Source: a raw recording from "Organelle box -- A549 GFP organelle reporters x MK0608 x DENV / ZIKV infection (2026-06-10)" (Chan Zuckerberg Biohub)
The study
Live human lung adenocarcinoma A549 cells carry a GFP organelle marker and an mCherry virus reporter. Wells are uninfected or infected with dengue or Zika virus, with MK-0608 (a chemical inhibitor that blocks viral genome replication) or its solvent DMSO.

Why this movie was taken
It is one field of many in a systematic collection, not chosen for what it shows. Cells were given dengue virus and 30 uM MK-0608. Top left: GFP-SEC61B, endoplasmic reticulum. Top right: label-free phase, one plane. Bottom left: mCherry pAL40, a dengue infection sensor; from general knowledge, such sensors are anchored in the endoplasmic reticulum and move to the nucleus once cut by the viral protease. Bottom right: merge, GFP green, mCherry magenta. Four frames at 0, 6, 12 and 18 h after the first; filming began a few hours after virus was added, dose not given. 0.352 µm per pixel. GFP is a maximum projection that may miss part of the cells' depth. Gamma is 0.7, contrast is fixed and bright parts can saturate; bleaching, drift and focus are uncorrected. Cells can move, divide or detach unseen between frames. Comparison wells: infected with DMSO, and uninfected with either treatment.

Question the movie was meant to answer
In cells given dengue virus and MK-0608, do the sensor's distribution, the endoplasmic reticulum marker or the cells change over 18 h, and if so, how?

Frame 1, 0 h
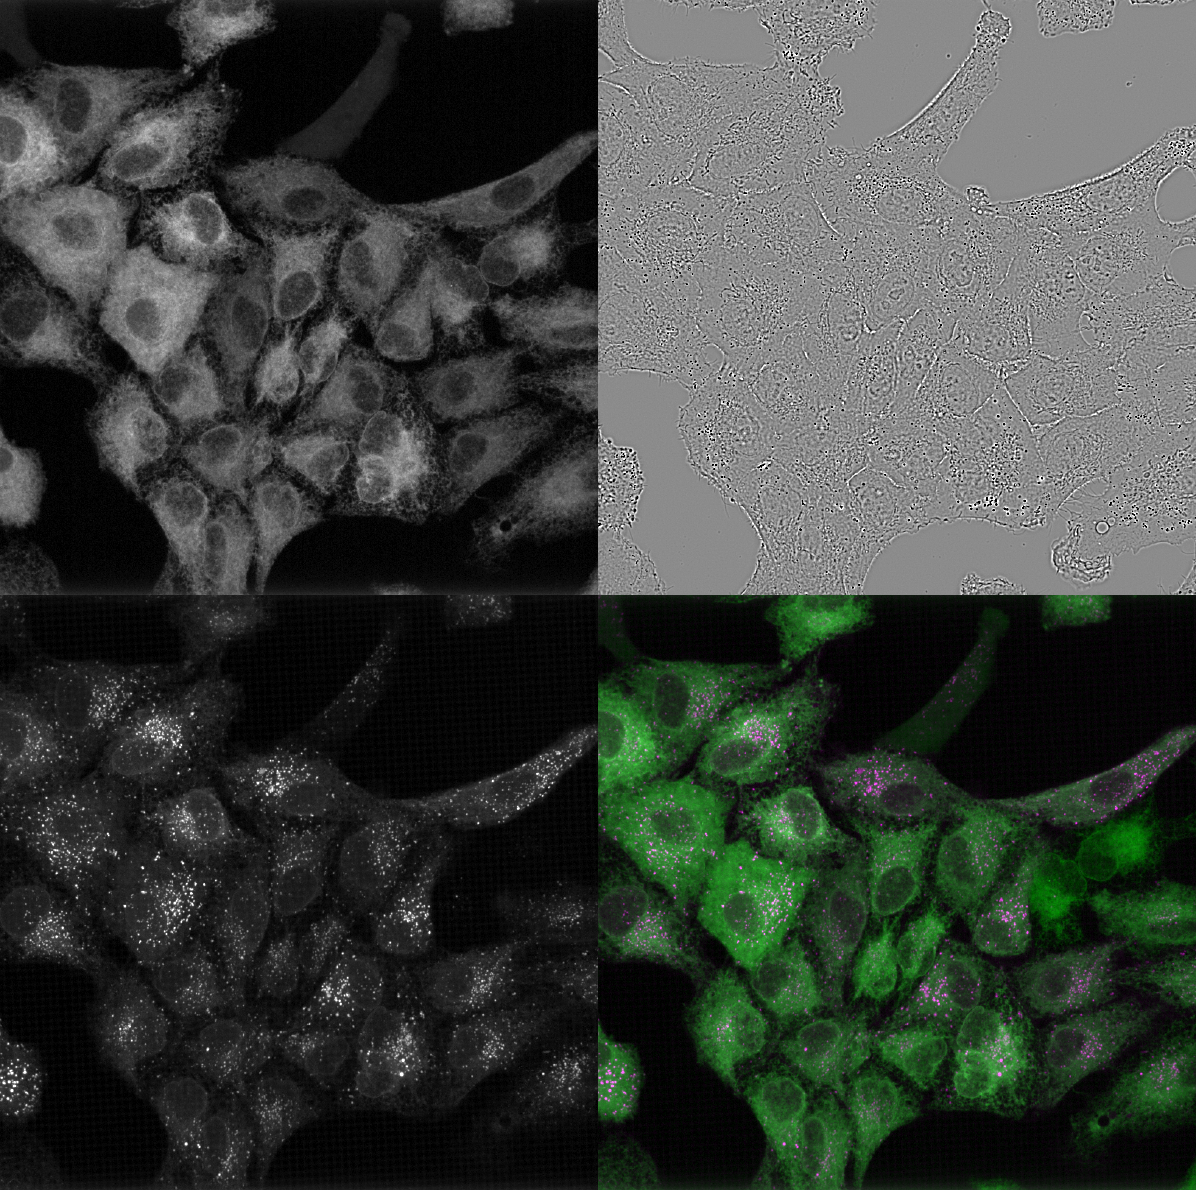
These A549 lung epithelial cells carry two proteins of the endoplasmic reticulum (ER), the organelle dengue depends on. SEC61B belongs to the channel that passes new proteins into the ER. From other work, dengue RNA is translated there into a polyprotein, which the viral protease NS2B-NS3 helps cut, and the genome is copied in pockets of ER membrane. MK-0608, an adenosine analogue, stops the viral polymerase extending RNA. Incoming genomes could still be translated, but without amplification little protease should accumulate, so the sensor should stay uncut and out of the nucleus.

Now the cells form a spread, cohesive island with intact borders and open ground around it. SEC61B marks the nuclear envelope and a reticulum that is dense near the nucleus and lacy at the edges, with no obvious collapse. The sensor is faint across the cytoplasm and nuclear rims, with bright puncta mostly clustered beside nuclei; these are probably lysosomes holding degradation-resistant mCherry, though no marker confirms it. Nuclei are not filled with sensor, so cleavage is not evident. Two adjoining SEC61B-positive cells have almost no sensor and could not report infection. A few hours after virus addition, this pattern fits blocked replication, early infection or uninfected cells equally well.

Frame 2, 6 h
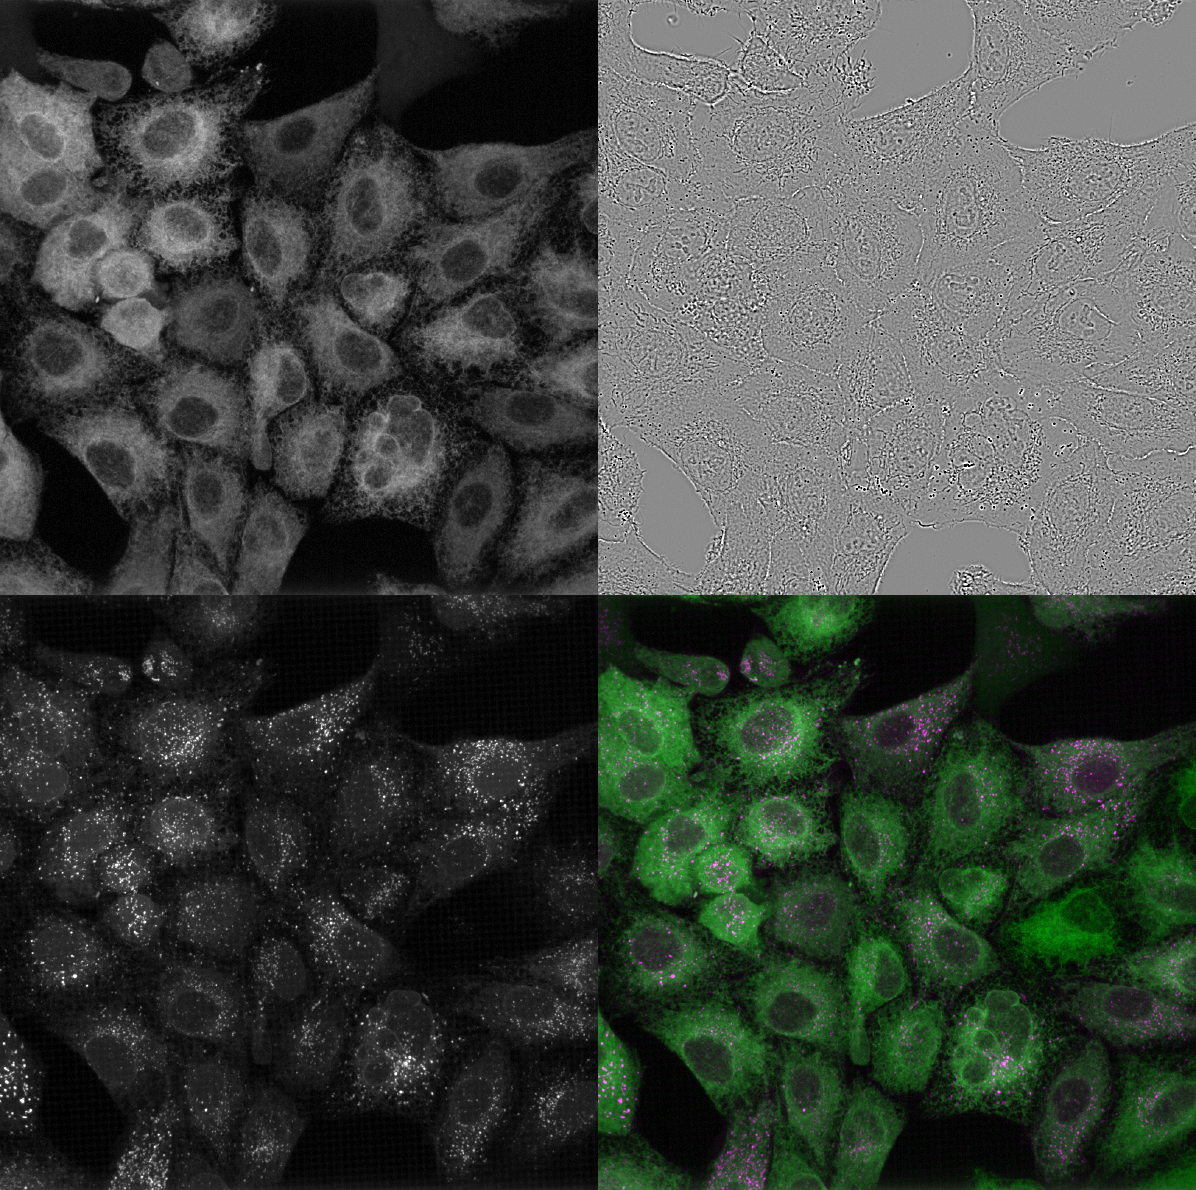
The cells keep moving and spreading while the sensor still gives no clear sign of viral protease. The island has rearranged and covers some of the formerly open ground, with cell borders intact. Around many nuclei the SEC61B network remains continuous, and its lacy outer mesh is easier to see, probably because flatter cells spread their ER thinly; I see no common collapse or clumping.

The sensor's puncta persist, in many cells scattered around the nucleus rather than gathered on one side. A few nuclei carry a faint sensor haze, roughly as dim as the cytoplasm, but none fills brightly, so I would not call this cleavage. At least one SEC61B-rich cell still lacks sensor.

Two small, compact neighbours are probably recent daughters, though no division was caught. One cell's nucleus, already lobed, now shows several envelope-bound compartments, perhaps from faulty mitosis, which is common in cancer lines. Blocked replication fits, but so does absent or early infection.

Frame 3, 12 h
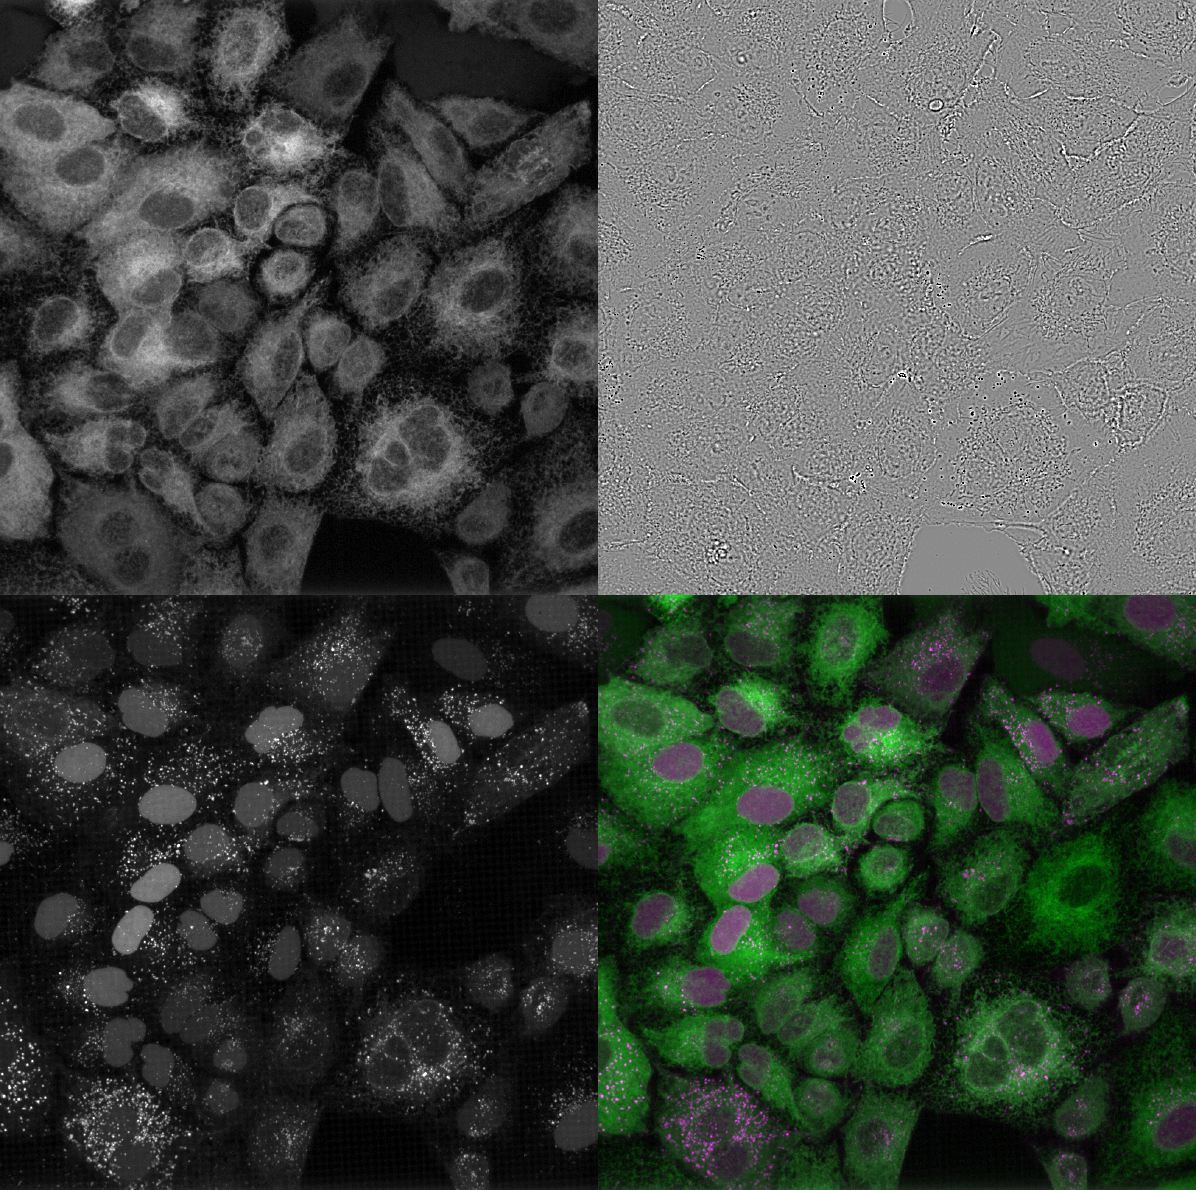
The sensor now reports probable viral protease activity. In more than a dozen cells it fills the nucleus evenly, commonly two to seven times brighter than the surrounding cytoplasm, as expected once NS2B-NS3 frees it from the ER. My first-note expectation that it would stay uncut fails for these cells. The faint haze at 6 h need not have been early cleavage, because uninfected nuclei look just as hazy.

Uninfected cells of the same experiment, with or without MK-0608, show no such filling by now, so neither background cleavage nor the drug alone explains it. In a vehicle-treated dengue field some nuclei had filled by 6 h and most have by 12 h, so the inhibitor probably slows infection without silencing it. Some genomes may still be copied, or incoming RNA may have made enough protease. Cells differ: some nuclei are bright, others dim or unfilled, including the multi-compartment one, and the sensor-poor cell cannot report.

Several positive cells have dense SEC61B beside an indented or lobed nucleus, but over the whole field such dense patches are no more extensive than in uninfected cells, so ER remodelling is not yet established. Small paired cells suggest recent divisions, and the layer has filled most open ground without obvious widespread death.

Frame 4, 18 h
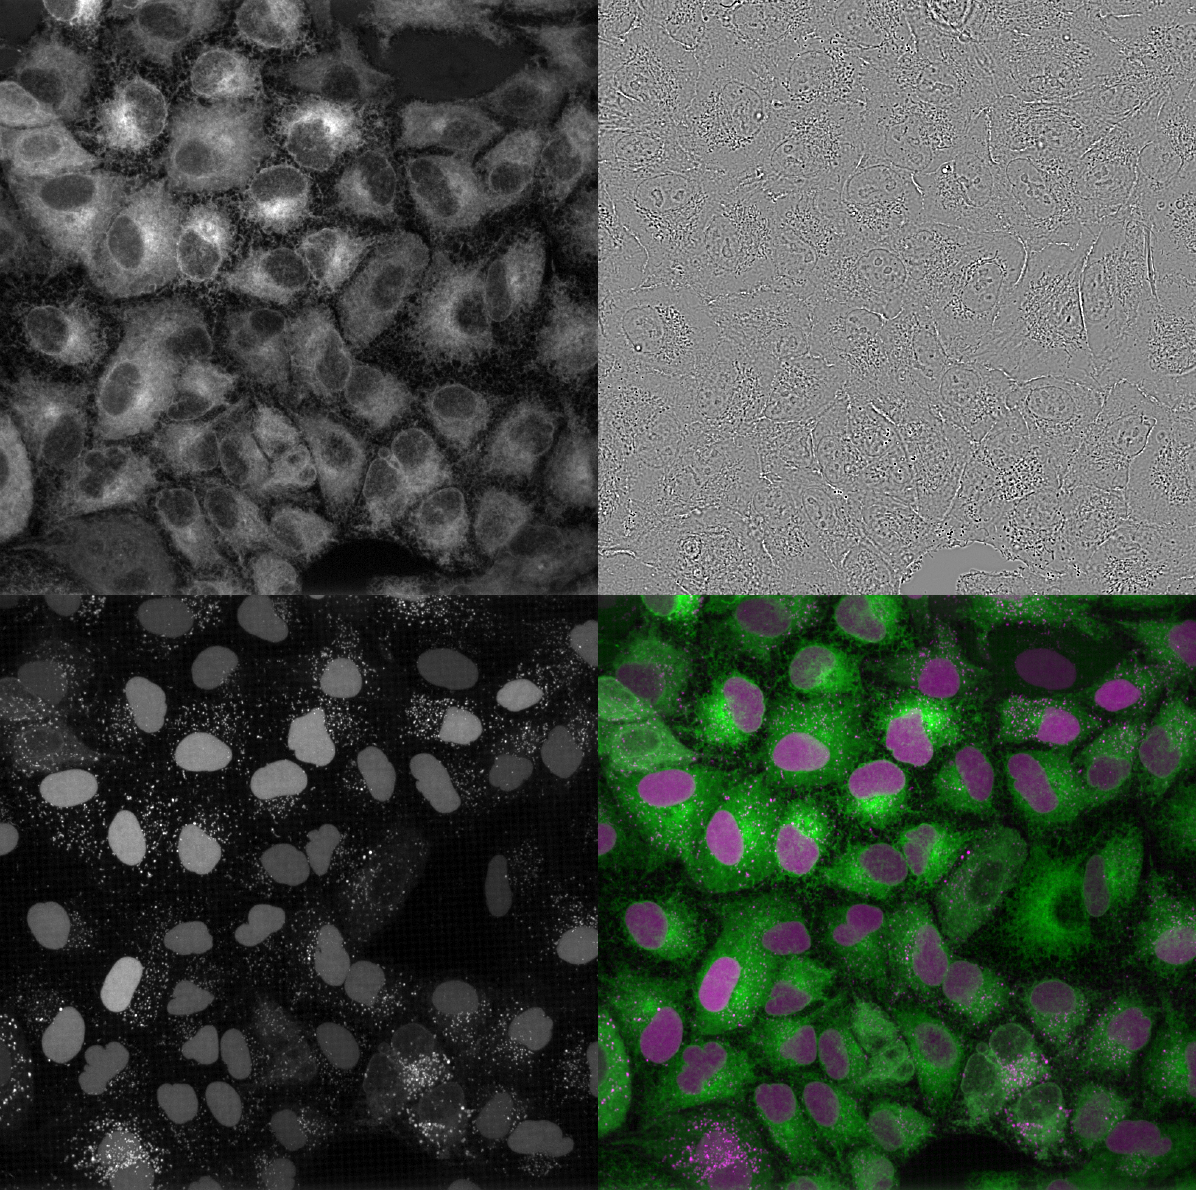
Sensor cleavage has spread to most cells, so viral protease is probably accumulating across the layer despite MK-0608. Most nuclei are now evenly filled, many brighter than at 12 h, while the diffuse cytoplasmic sensor has fallen to about half its 0 h level, as expected if the ER-anchored pool is being converted. Uninfected cells keep both their diffuse sensor and their unfilled nuclei, with or without the drug, so background cleavage and bleaching do not explain this. Because cut sensor can build up in the nucleus, its brightness reports past cleavage as well as current activity. Staggered first infections could explain the increase; new spread is possible but unproven.

A few cells, including what is probably the multi-compartment one, keep dim nuclei and sensor on their ER and envelopes.

More positive cells now hold dense SEC61B in a cap against a flattened or indented nucleus, with lacy ER beyond. Crowded uninfected cells also have ER beside indented nuclei, but it is usually less dense. In other work dengue and Zika gather ER into perinuclear replication compartments (PMC10754076), so early remodelling is plausible. In a vehicle-treated dengue field the caps are far brighter and more extensive, and most nuclei had filled by 12 h. MK-0608 therefore seems to delay infection and restrain ER remodelling without blocking either fully. The layer stays nearly confluent without obvious death.

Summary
Dengue translates its polyprotein at the endoplasmic reticulum (ER). The viral protease, which helps process it, should also cut the ER-anchored sensor and send it to the nucleus. MK-0608 should starve this system by stopping genome copying. At 0 h the sensor lay faintly on the ER and nuclear rims, with bright puncta, and the cells formed an island. At 6 h some nuclei carried a faint haze, no stronger than in uninfected cells. By 12 h more than a dozen nuclei were evenly filled, and by 18 h most were, while the diffuse ER-bound pool fell by about half. This overturned my first expectation that the sensor would stay uncut. Uninfected cells, with or without the drug, did not fill their nuclei; in a vehicle-treated dengue field some filled by 6 h and most by 12 h. The likeliest reading is that viral protease accumulated late, and at different times in different cells, because MK-0608 slowed infection without stopping it. SEC61B stayed a continuous network, with dense patches beside the nucleus in some positive cells by 18 h. The layer meanwhile became nearly confluent, without obvious widespread death.

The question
All three changed. The sensor moved from the ER into most nuclei, clearly between 6 and 18 h; its absence from uninfected wells ties this to virus, and rising nuclear signal cannot be bleaching. Three other fields of the same treated well behaved alike. SEC61B formed dense juxtanuclear caps in a subset of cells by 18 h, a modest change: over the whole field such patches covered under 1% of the area, against about 6% in the vehicle field and up to about 0.5% in uninfected fields. Crowding and cell thickness may contribute. Cells moved, became more numerous in the field and covered open ground, as uninfected cells also crowded together.

The comparison supports a delay of roughly one 6 h interval in sensor cleavage and weaker ER remodelling with MK-0608. It rests on one vehicle field in one well, so the size of the delay is uncertain. The sensor does not measure viral RNA, so how much copying escaped the drug is unknown. In earlier work the drug's half-effective dose against flaviviruses was 5 to 15 µM (PMC4862633), so some escape at 30 µM is plausible.

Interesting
1. A few cells, some adjacent, still hold uncut sensor on their ER at 18 h beside filled neighbours. They may be uninfected, late, or better at activating MK-0608, which acts as its triphosphate. The pattern is clear, the cause open. Track lineages, then stain for viral RNA and NS3 and measure drug triphosphate.

2. By 18 h sensor cleavage under MK-0608 had nearly caught up with the vehicle field, but SEC61B caps had not. ER remodelling may need more viral product, or more time, than sensor cutting, which could run near completion on little protease. Confidence is moderate, with one vehicle field. Test with a drug dose series, staining NS4B and double-stranded RNA in cells matched for nuclear sensor. Puncta dimming is not a comparable clue: uninfected cells show it too.

3. Dense SEC61B often sits in a nuclear indentation, and several filled nuclei are lobed. Replication membranes may press on the nucleus, but crowded uninfected cells also have indented nuclei beside ER, as a centrosome-Golgi region would produce. The vehicle field's brighter caps and lobed nuclei favour a viral contribution. Stain for double-stranded RNA, Golgi and lamin, use electron microscopy, and compare cells at equal density.

